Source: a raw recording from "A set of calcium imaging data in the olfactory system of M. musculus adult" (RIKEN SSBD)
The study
In vivo two-photon GCaMP imaging of the adult mouse olfactory system, from sensory neurons to mitral/tufted cells, comparing activity during nasal airflow and during odors at several dilutions.

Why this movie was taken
One of a series pairing acetophenone 1:100 or guaiacol 1:1000 with periodic or continuous airflow; this is acetophenone, periodic (one artificial sniff per 0.6 s). Odor, dilution and airflow are inferred from file labels, the sniff period partly from signals. Filmed: olfactory bulb mitral/tufted cells, inferred to be dendrites in glomeruli; GCaMP variant not recorded. Both panels show the same 509 x 24 µm strip. Top: fluorescence (gray, fixed contrast, lightly smoothed). Bottom: dF/F against the 47-52 s mean, blurred 4 µm: black no change, red +30%, yellow +80%, white +150% or more, blue -25%, cyan -50%. Detector offset is not subtracted, so dF/F sizes are approximate. Frames are 0.106 s apart, each the mean of 3 scans, covering 47.0-68.8 s of a 76 s recording. Stimulus times are not recorded; onset near 54 s is inferred from sampled trials of the series, and offset is unknown. No motion or bleaching correction.

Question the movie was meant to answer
Does fluorescence along the strip change during odor delivery with periodic airflow, where, in which direction, and with what timing relative to the sniff cycle?

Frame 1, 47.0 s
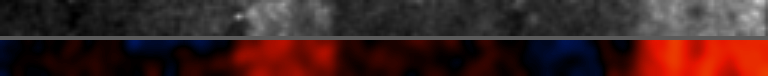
The strip probably crosses several glomeruli in the olfactory bulb, where mitral and tufted cells each send an apical dendritic tuft into one glomerulus. There, axons of sensory neurons sharing one odorant receptor release glutamate onto the tufts. Depolarization and spiking admit calcium, which GCaMP reports with some lag, while periglomerular and granule cell inhibition shapes the output. In other work, airflow itself makes some olfactory sensory neurons fire (PMC13116878), so odorless sniffs can drive some glomeruli. The experiment asks how acetophenone, drawn in by one artificial sniff every 0.6 s, changes that rhythm.

Odor has probably not arrived yet, but two territories are already active. One, about 65 µm wide and a third of the way along the strip, is roughly 17% above its own 47-52 s mean; the other, at least 85 µm wide and cut off by the far end, is about 32% above its own. Their abrupt borders fit separate glomeruli whose tufts rise together. The tissue between stays near its mean, and its faint dips are too weak to call inhibition. The two are probably near a peak of airflow-driven activity, though one frame cannot exclude spontaneous activity; a repeat every 0.6 s would support sniff coupling.

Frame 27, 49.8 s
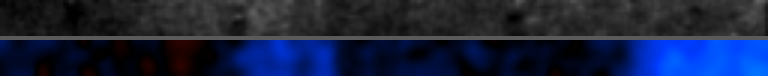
The two glomerular territories rise and fall repeatedly before odor, as expected if each artificial sniff drives their mitral/tufted tufts. Their pulses repeat every 0.60 s: both were high at 47.0 and 48.8 s, three periods apart, and low at 47.4, 48.0 and 49.8 s, all at about the same later point of the cycle. In a companion trial with continuous airflow these pre-odor pulses are absent, so pulsed airflow is the likely drive.

The territories are not quite in step. At 49.3 s the far-end tufts are already high while the other territory is near its mean; at 48.4 s the far-end tufts have fallen slightly below theirs while the other stays slightly above. The far glomerulus leads by about 0.06 s, perhaps through earlier sensory input or different local inhibition.

The present dip, deeper at the far end, is the trough between sniffs measured against a cycle-wide mean, so it does not demonstrate active inhibition. Surrounding tissue pulses only weakly, by about 5-7% either way, and the tissue does not shift measurably, so motion is an unlikely source of the sharply bounded swings.

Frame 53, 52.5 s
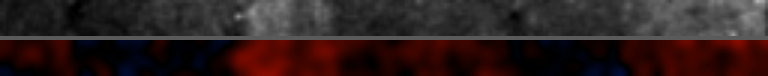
The mitral/tufted tufts keep following the airflow rhythm, with no sign of odor yet. Placed on a 0.6 s cycle, the new samples match earlier ones: 51.1 s repeats 49.3 s, with far-end tufts strongly raised while the other territory is near its mean; 50.2 s repeats 48.4 s; 51.6 s is again a shared trough. This agreement strengthens sniff coupling, although no sniff trace was recorded.

The far glomerulus leads on both the rise and the fall. At 50.7 and now 52.5 s, equivalent late points, its tufts have fallen to slightly above their mean while the other territory remains higher. On this cycle, the far-end tufts rise within about 0.1-0.2 s and decline over roughly 0.3 s, a decline slowed by calcium clearance and GCaMP kinetics. Earlier airflow-driven sensory input or quicker local inhibition could explain the lead.

Intervening tissue weakly follows the swings, probably through diffuse neuropil or out-of-focus signal. The present modest rise is therefore sniff phase, not an odor response.

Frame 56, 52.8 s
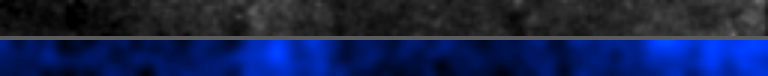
The mitral/tufted tufts finish one airflow-driven calcium transient and settle into the trough before the next sniff, with the far glomerulus again leading. Its tufts go from slightly above their mean at 52.5 s to clearly below it a tenth of a second later. They reach about a quarter below by 52.7 s and then stay a fifth or so below. The other territory starts higher, passes its mean around 52.6 s and is still falling at 52.8 s. The lag now shows within a single decay, so it no longer rests on comparing separate cycles.

The far-end plateau suggests its calcium has nearly cleared, probably because sensory input has ended and pumps and GCaMP have caught up; faster local inhibition could help. The two halves of the other territory fall in step, as expected if its tufts belong to one glomerulus.

Intervening tissue sinks weakly too, probably as diffuse neuropil signal. The trough falls two sniff periods after that at 51.6 s, so nothing here requires odor.

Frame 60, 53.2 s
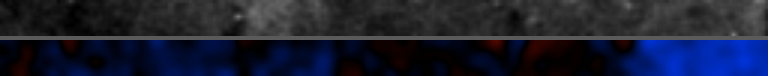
The tufts complete another airflow-driven calcium transient, and the far glomerulus leads on both rise and fall within one cycle. Its tufts jump from the 52.8 s trough to about 30% above their mean within a tenth of a second, while the other territory only regains its own mean. At 53.0 s both are raised. The far-end tufts then drop to near their mean at 53.1 s and about a fifth below at 53.2 s, as the other territory, after a smaller rise, slips just under its mean.

The fast rise fits synchronous sensory input calling up depolarization and calcium entry across a whole glomerulus; the fall over about 0.2 s probably reflects input ending plus calcium clearance, perhaps sharpened by inhibition. Intervening tissue peaks weakly near 53.1 s, after the far-end tufts have fallen, so their stray light alone is an unlikely source; diffuse neuropil with later timing is possible. Timing and size match earlier cycles, giving no sign of odor.

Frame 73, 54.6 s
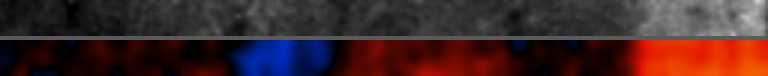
The far glomerulus may be the first to respond to odor. Through 54.4 s its tufts follow the sniffs as before, swinging between about 30% above and 28% below their mean, the same range as earlier cycles. At 54.6 s, where a 0.6 s cycle predicts a trough about a fifth below their mean, they are already about 40% up, while the other territory is in its trough, 10-15% below.

The far-end tufts thus rose roughly a tenth of a second early and somewhat higher. Odor reaching sensory neurons that feed this glomerulus could add to airflow drive and recruit its tufts sooner, fitting the inferred onset near 54 s. One early cycle could still be natural variation, but no earlier cycle here shows such an advance, and a repeat trial with the same odor shows a similar one. A stretch of intervening tissue near the middle of the strip is about 10% up rather than in its usual slight dip, so it may be starting to respond too. The other territory's dip needs no odor-evoked inhibition.

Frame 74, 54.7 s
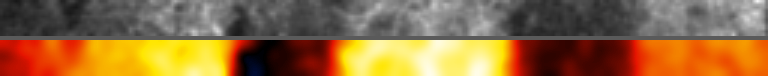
Odor has almost certainly reached the sensory neurons: mitral/tufted tufts that barely followed airflow now fill with calcium within about a tenth of a second. A middle territory about 115 µm wide jumps from slightly raised to roughly 80-150% above its mean. The near-end tissue rises about 30-100%, strongest beside the airflow territory; its weaker outer part may belong to another glomerulus. Sharp borders and brightening of the raw fluorescence fit whole glomeruli recruited by receptors sensitive to acetophenone. I had called this tissue diffuse neuropil, but much of it is glomerular.

The rise falls where a 0.6 s cycle predicts the early sniff phase, three periods after 52.9 s, so inhaled odor probably triggers it. The airflow territory merely regains its mean, as it did then, showing neither clear odor drive nor suppression. The far-end tufts reach about 50%, moderately above that cycle. A neighboring stretch barely rises, so recruitment is selective.

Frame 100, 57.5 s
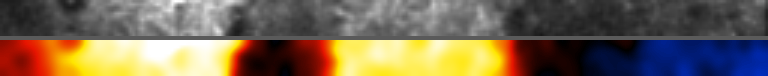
The odor-recruited tufts fill and partly empty on every sniff, and their calcium never returns to baseline in between. The near-end and middle tufts are already far above 150%, probably near 200%, at the first full sniff at 54.9 s, and peak again every 0.6 s. Between sniffs they fall to about 80-90% at 55.3 s but to 50-60% by 57.1 s. Repeated odor-driven input therefore arrives before calcium clears. The response already adapts, faster in the middle, where peaks slip to about 150% by 57.4 s; receptor adaptation or feedback inhibition could explain this.

The far glomerulus is drawn in too. Its tufts now peak 50-60% above their mean, against about 30% before odor, while their troughs stay about 20% below. In a companion trial with continuous airflow, pulses of the same odor drive these tufts past 100%, so acetophenone probably excites them directly. They peak about 0.15 s before the other odor tufts, a quarter of a cycle.

The other airflow territory keeps pulsing with smaller swings around its mean. Its side facing the middle rises by nearly 20% on average, perhaps through stray light from its neighbor. It shows no sustained suppression.

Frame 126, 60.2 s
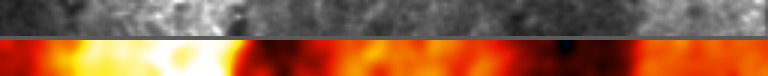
The odor-recruited tufts keep taking in calcium on every sniff, but the middle ones adapt steadily, and the order within the cycle is now clearer. On a 0.6 s cycle, the far glomerulus starts rising at 58.9 s, while the near-end and middle tufts are still at their lowest, roughly 55% and 35% above their means. It peaks at the phase of 58.4 and 60.2 s, when the near-end tufts are already strong but the middle ones only partway up. By the phase of 57.9 s both odor territories are highest and the far end is falling. The other odor tufts thus lag it by roughly 0.1-0.2 s. A similar lag appears when the same odor comes in continuous airflow, so slower odor signaling on top of airflow is an unlikely cause; different receptor kinetics or local circuits fit better.

The middle tufts' peaks fall from about 130% to 100%, and their troughs also sink, while the near-end tufts lose far less. The weaker middle response at 60.2 than 58.4 s, the same phase, is part of that decline. In other work, glutamate input to mitral/tufted tufts adapts differently from glomerulus to glomerulus (PMC8059884). The other airflow territory dips slightly only in the odor territories' trough, arguing against sustained suppression.

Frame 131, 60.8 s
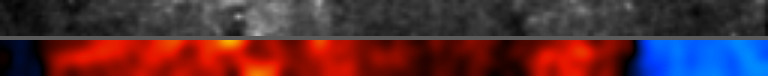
The odor response ends, and the far glomerulus misses its next pulse although the sniff itself arrives. The near-end and middle odor territories peak for the last time at about 60.3-60.4 s, the near end around 150% or more and the middle about 90% over its mean, while the far glomerulus is already falling, confirming its lead. Odor-driven calcium then drains over about 0.4 s to roughly 25% and 10-15%, below their 58.9 s trough.

The far-end tufts should have begun rising by 60.7 s, the phase of 58.9 s, yet sink to about a third below their mean and stay there at 60.8 s. The other airflow territory, however, rises from about 10% to 20-25% just when a 0.6 s cycle predicts. A missed sniff therefore does not fit; the failure belongs to the far glomerulus. Its sensory neurons may be refractory after their odor drive, or its tufts or axon terminals inhibited. A repeat trial shows the same silence at the same moment.

The poorly recruited stretch beside the far glomerulus rises to about 20-25%. Release from lateral inhibition is one guess, delayed excitation another. The outermost near-end tissue falls to its mean or just below, supporting a separate glomerulus there.

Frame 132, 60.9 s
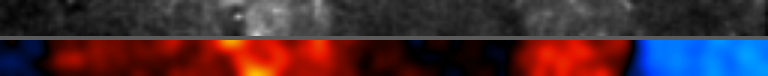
The far glomerulus has now missed a whole airflow transient while its neighbor a third of the way along answers the same sniff. On a 0.6 s cycle the airflow territory should peak about now, and it does, at about 25-35% above its mean. The far-end tufts, which normally lead it, instead lie about a third below theirs. The silence is therefore selective, from reduced sensory input to this glomerulus or inhibition of its tufts rather than from a stopped sniff.

The near-end and middle odor territories keep emptying, to roughly 13% above and about at their means, at a phase when they had been peaking. With airflow still arriving, this means odor has probably stopped, and pumps clear the remaining calcium.

The stretch beside the far glomerulus holds near 25% with sharp borders, so it is probably a glomerulus of its own. Its rise against falling neighbors argues against a uniform focus shift. Release from inhibition while other glomeruli quieten is one guess; slow, late excitation is another.

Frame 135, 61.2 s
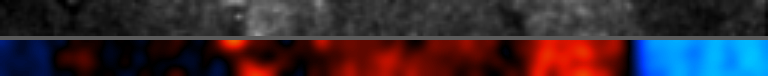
The far glomerulus stays silent as the airflow territory completes a normal-looking pulse. The far-end tufts sink to about 42% below their mean, lower than their pre-odor troughs of about 30%. That mean includes sniff-driven peaks, so skipping a peak gives pumps longer to clear calcium and could alone lower the level, though inhibition could add to it. The near-end odor tufts drain to about their mean.

The airflow territory fades from about 25-35% to 5-10%, reaching its trough when a 0.6 s cycle predicts. Its peak-to-trough swing of about 20-25% shows that sniffs are still driving it. The glomerulus beside the far one holds near 25%, so its slow rise and the airflow territory's pulse probably have different causes.

The middle odor territory, near its mean through 61.1 s, rises broadly to about 13% at 61.2 s, without a far-end pulse or a near-end rise. It comes much later in the sniff cycle than the odor peaks did. A trace of residual odor recruiting these tufts slowly could do this, but one weak frame cannot exclude spontaneous activity.

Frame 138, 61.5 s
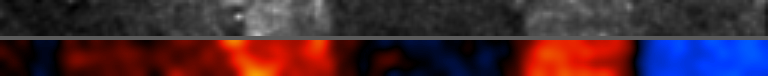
The far glomerulus begins to answer airflow again, weakly, while the other airflow territory pulses as in the sniff before. The far-end tufts recover from about 42% below their mean to about 17% below by 61.4 s, then slip, whereas the airflow territory climbs from about 10% to 25-30% above its mean and is still high at 61.5 s. On a 0.6 s cycle, the trough, rise and far-end lead match those at 52.8-53.1 s. Because the airflow territory keeps its swing, the small far-end rise suggests partial recovery of that glomerulus from a brief refractory or inhibited state, not weaker airflow.

The middle odor tufts sink back to about their mean, so their rise at 61.2 s was a brief pulse rather than a new odor response. The near-end tufts gain only about 10%. Odor has probably stopped reaching them effectively.

The glomerulus beside the far one stays up, near 30-35%. Sustained release from inhibition remains a guess, and opposite changes among neighbors argue against a uniform focus shift.

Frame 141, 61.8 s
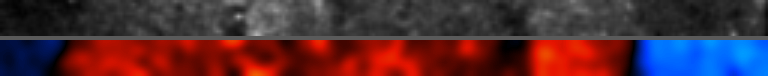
The odor-recruited tufts take in a little calcium again while the airflow-driven tufts empty between sniffs. The middle tufts stay near their mean through 61.6 s, then rise across the territory to about 13% by 61.7 s and 20% by 61.8 s. The near-end tufts climb to a similar level. Meanwhile the far glomerulus falls back to about 35-40% below its mean, and the airflow territory fades from about 25-30% to 15-18%, in its usual trough.

The middle rise comes one 0.6 s period after its rise at 61.2 s, so this weak pulse is probably sniff-locked. Sniffs carrying residual odor could drive both; they fall about half a cycle from the earlier odor peaks, as might happen if a low concentration recruits sensory neurons slowly, and delayed rebound within the circuit is another possibility. The lag behind the far-end recovery is now about 0.4 s, against roughly 0.15 s during odor. A repeat trial shows the same late pulses, which makes spontaneous tufted-cell activity unlikely.

The outermost near-end tissue dips below its mean as its neighbor rises, further supporting a separate glomerulus.

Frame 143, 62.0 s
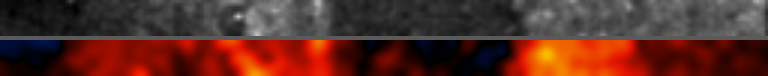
The far glomerulus regains more of its airflow response, while the odor-recruited tufts do not rise with it. The far-end tufts jump from about a third below their mean to slightly above it by 61.9 s, then reach about 10%. This fits synchronous sensory input, falling fifteen 0.6 s periods after the 52.9 s rise; the sniff rhythm therefore kept its phase throughout, as the airflow territory's uninterrupted pulses also indicate. That territory again follows, climbing from roughly 18% to 30%. The far-end peak has grown over the last two sniffs, as expected if its input or tufts are recovering stepwise.

The middle tufts instead lose calcium, from about 20% to near their mean, and the near-end tufts stay near 20%. At the matching phase of 54.7 s both rose steeply, so odor drive has probably ended or greatly weakened, although their late pulses leave another rise possible.

The glomerulus beside the far one grows from about 27% to 45%, most strongly on the side away from it, so spillover light is unlikely. Rising with its neighbor, it probably receives excitatory sniff input too; release from inhibition while neighbors quieten no longer suffices.

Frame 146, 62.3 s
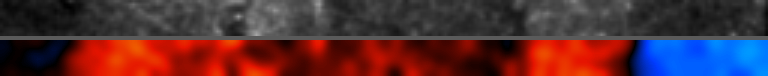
The far glomerulus ends a brief airflow transient and empties of calcium, after which the odor-recruited tufts rise, late in the same sniff cycle. The far-end tufts drop from about 10% above their mean to slightly below it by 62.1 s and about a third below by 62.3 s. Their fall is as quick as before odor, but their peak was smaller, so this glomerulus is probably still recovering while airflow itself continues.

The near-end tufts climb gradually from about 18% to 29%. The middle tufts stay near their mean through 62.2 s, then rise broadly to about 13%. This is their third weak rise about 0.6 s apart, which favors sniff-locked input over spontaneous activity. It trails the far-end jump by about 0.4 s; residual odor or slow recruitment by airflow could explain it.

The airflow territory fades to about 15% at its usual trough. The glomerulus beside the far one slips only from about 45% to 30%, so its calcium probably reflects more sustained excitation.

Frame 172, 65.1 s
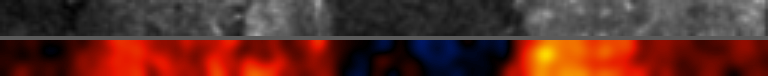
The far glomerulus has fully recovered its airflow response, while the last weak pulses in the middle glomerulus die away. The far-end tufts peak at about 27% by 62.6 s and 31% at 63.2 and 63.7 s, matching the 52.9 s phase and size, whereas 61.9 s at that phase only regained the mean. They are low at 64.1 and 64.7 s and about 10% up at 65.1 s, repeating 63.3 s. The neighboring airflow territory keeps pulsing, from 10-15% to about 30%, with roughly half its pre-odor swing. The far end's full swing argues that airflow is not the cause; the territory's own raised calcium or local inhibition could be.

The middle tufts still rise late in the cycle, by about 15% at 62.4 s and 8-9% at 63.0 and 63.6 s, and then stay at or slightly below their mean, as a fading odor residue would predict.

The near-end tufts hold 20-35%, strongest late in the cycle, and the glomerulus beside the far one about 30-55%. Lingering odor, prolonged local excitation or slow focus drift could sustain them. Repeat acetophenone trials show a similar rise beside the far glomerulus, which makes random drift unlikely there.

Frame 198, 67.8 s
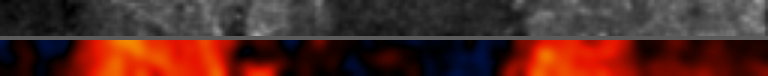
The tufts have settled into a steady airflow rhythm, but two glomeruli keep raised calcium long after the middle one lost its odor response. The far glomerulus is about 30% above its mean at 65.5 and 67.4 s, a fifth below at 66.5 s and near its mean at 67.8 s, much as at 66.0 s, three sniff periods earlier. The airflow territory still lags it; its troughs now come down to near its mean, though its cycle average stays about 15% up.

The near-end tufts stay about 20-45% up, highest late in the cycle, at 65.8, 67.0 and 67.7 s. The glomerulus beside the far one instead peaks near 50% at 65.1 and 66.9 s, just after the airflow peak, and eases to about 35-40%. Both probably still receive sniff-locked excitation, at different delays, on raised calcium. Slow drift alone cannot explain these pulses, though it or residual odor could raise the baseline, and small sniff-locked tissue motion could add to them. The middle tufts barely follow airflow now, by about 2% either way against 7% before odor, so even their small odorless response is reduced.

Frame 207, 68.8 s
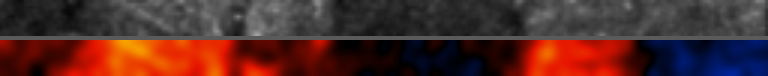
The airflow rhythm continues at full strength in the far glomerulus, while two other glomeruli still hold raised calcium about fourteen seconds after the inferred odor onset. The far-end tufts peak near 37-38% above their mean at 68.0 and 68.6 s, one 0.6 s period apart. In between they empty to about a fifth below it, then regain roughly 30% above it within a tenth of a second, fitting synchronous sensory input. The neighboring airflow territory follows more weakly and stays slightly raised as the far end falls at 68.8 s.

The near-end tufts stay about 25-45% up and the glomerulus beside the far one about 25-45%. At 68.2 s the first is low and the second high, but 68.8 s, at the same phase, repeats neither. Their sniff-locked pulses are small, about 5% either way, so slower changes can mask them in any one pair of frames. Slow excitation, residual odor or focus drift could sustain the raised level. The middle tufts stay near their mean, so their odor response has not returned despite strong airflow.

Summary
Mitral and tufted cell tufts fill glomeruli, where receptor-specific sensory axons excite them and local inhibition shapes the output; GCaMP reports the resulting calcium. Before odor (47.0-54.4 s), two probable glomeruli, the far-end one and another a third of the way along, pulsed every 0.60 s, the far one leading by about 0.06 s. A companion trial with continuous airflow lacks these pulses, so sniffs probably drive them.

At 54.6-54.7 s the far tufts rose early, then near-end and middle tufts, nearly silent until then, filled with calcium within about 0.1 s, probably as acetophenone reached their sensory neurons. They exceeded 150% by 54.9 s and pulsed on each sniff. Middle peaks fell from about 200% to 90% by 60.4 s; near-end peaks held better. After that they drained, so odor had probably ended. The far tufts then fell silent for about two sniffs while the airflow territory kept pulsing on time, so the sniffs had not stopped. The far response returned stepwise from 61.4 s and was full by 62.6 s. The middle glomerulus gave a few weak late pulses until 63.6 s. Near-end tufts and the glomerulus beside the far one still held calcium roughly 25-45% above baseline at 68.8 s.

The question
Largely answered. Fluorescence rises strongly and selectively in the near-end and middle territories, from 54.7 s through the last peaks near 60.3 s. The far glomerulus adds odor drive to its rhythm: peaks grow from about 30% to 50-60%, with troughs still about 20% below the pre-odor mean. The other airflow territory keeps pulsing near its mean, with smaller swings. The far tufts lead; the near-end and middle odor tufts follow by about 0.15 s (54.9-60.3 s). The clear downward effect comes after odor, in the far glomerulus (60.7-61.8 s). Odor and sniff times were not recorded, so attribution to acetophenone and absolute sniff latency remain inferred; 0.106 s frames and GCaMP kinetics blur short lags.

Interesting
1. The glomerulus beside the far one barely responds during odor but is raised from 60.8 s to the end. The repeat trial and the continuous-airflow trial with acetophenone show it too, so random focus drift is unlikely. Delayed excitation and release from inhibition remain open; in other work glutamate input can rise slowly or outlast odor (PMC8059884). Glutamate imaging on these tufts and local GABA blockade would separate them.

2. Near-end tufts stay raised after the middle ones fall silent, so odor aftereffects differ between glomeruli, through residual odor at sensitive receptors or prolonged local excitation. The size varies: in a repeat trial the near-end level is only about 10%. Imaging sensory axons and mitral/tufted tufts together, with odor concentration monitored, would locate the cause.

3. The far glomerulus goes silent at 60.7-61.3 s, just after odor, while another glomerulus answers the same sniffs. The repeat trial shows the same gap. Tired or refractory sensory neurons, inhibited axon terminals and inhibited tufts all fit. The selectivity is clear, the mechanism unknown. Imaging the sensory axons of this glomerulus across odor offset, with nasal pressure recorded, would separate input loss from circuit inhibition.

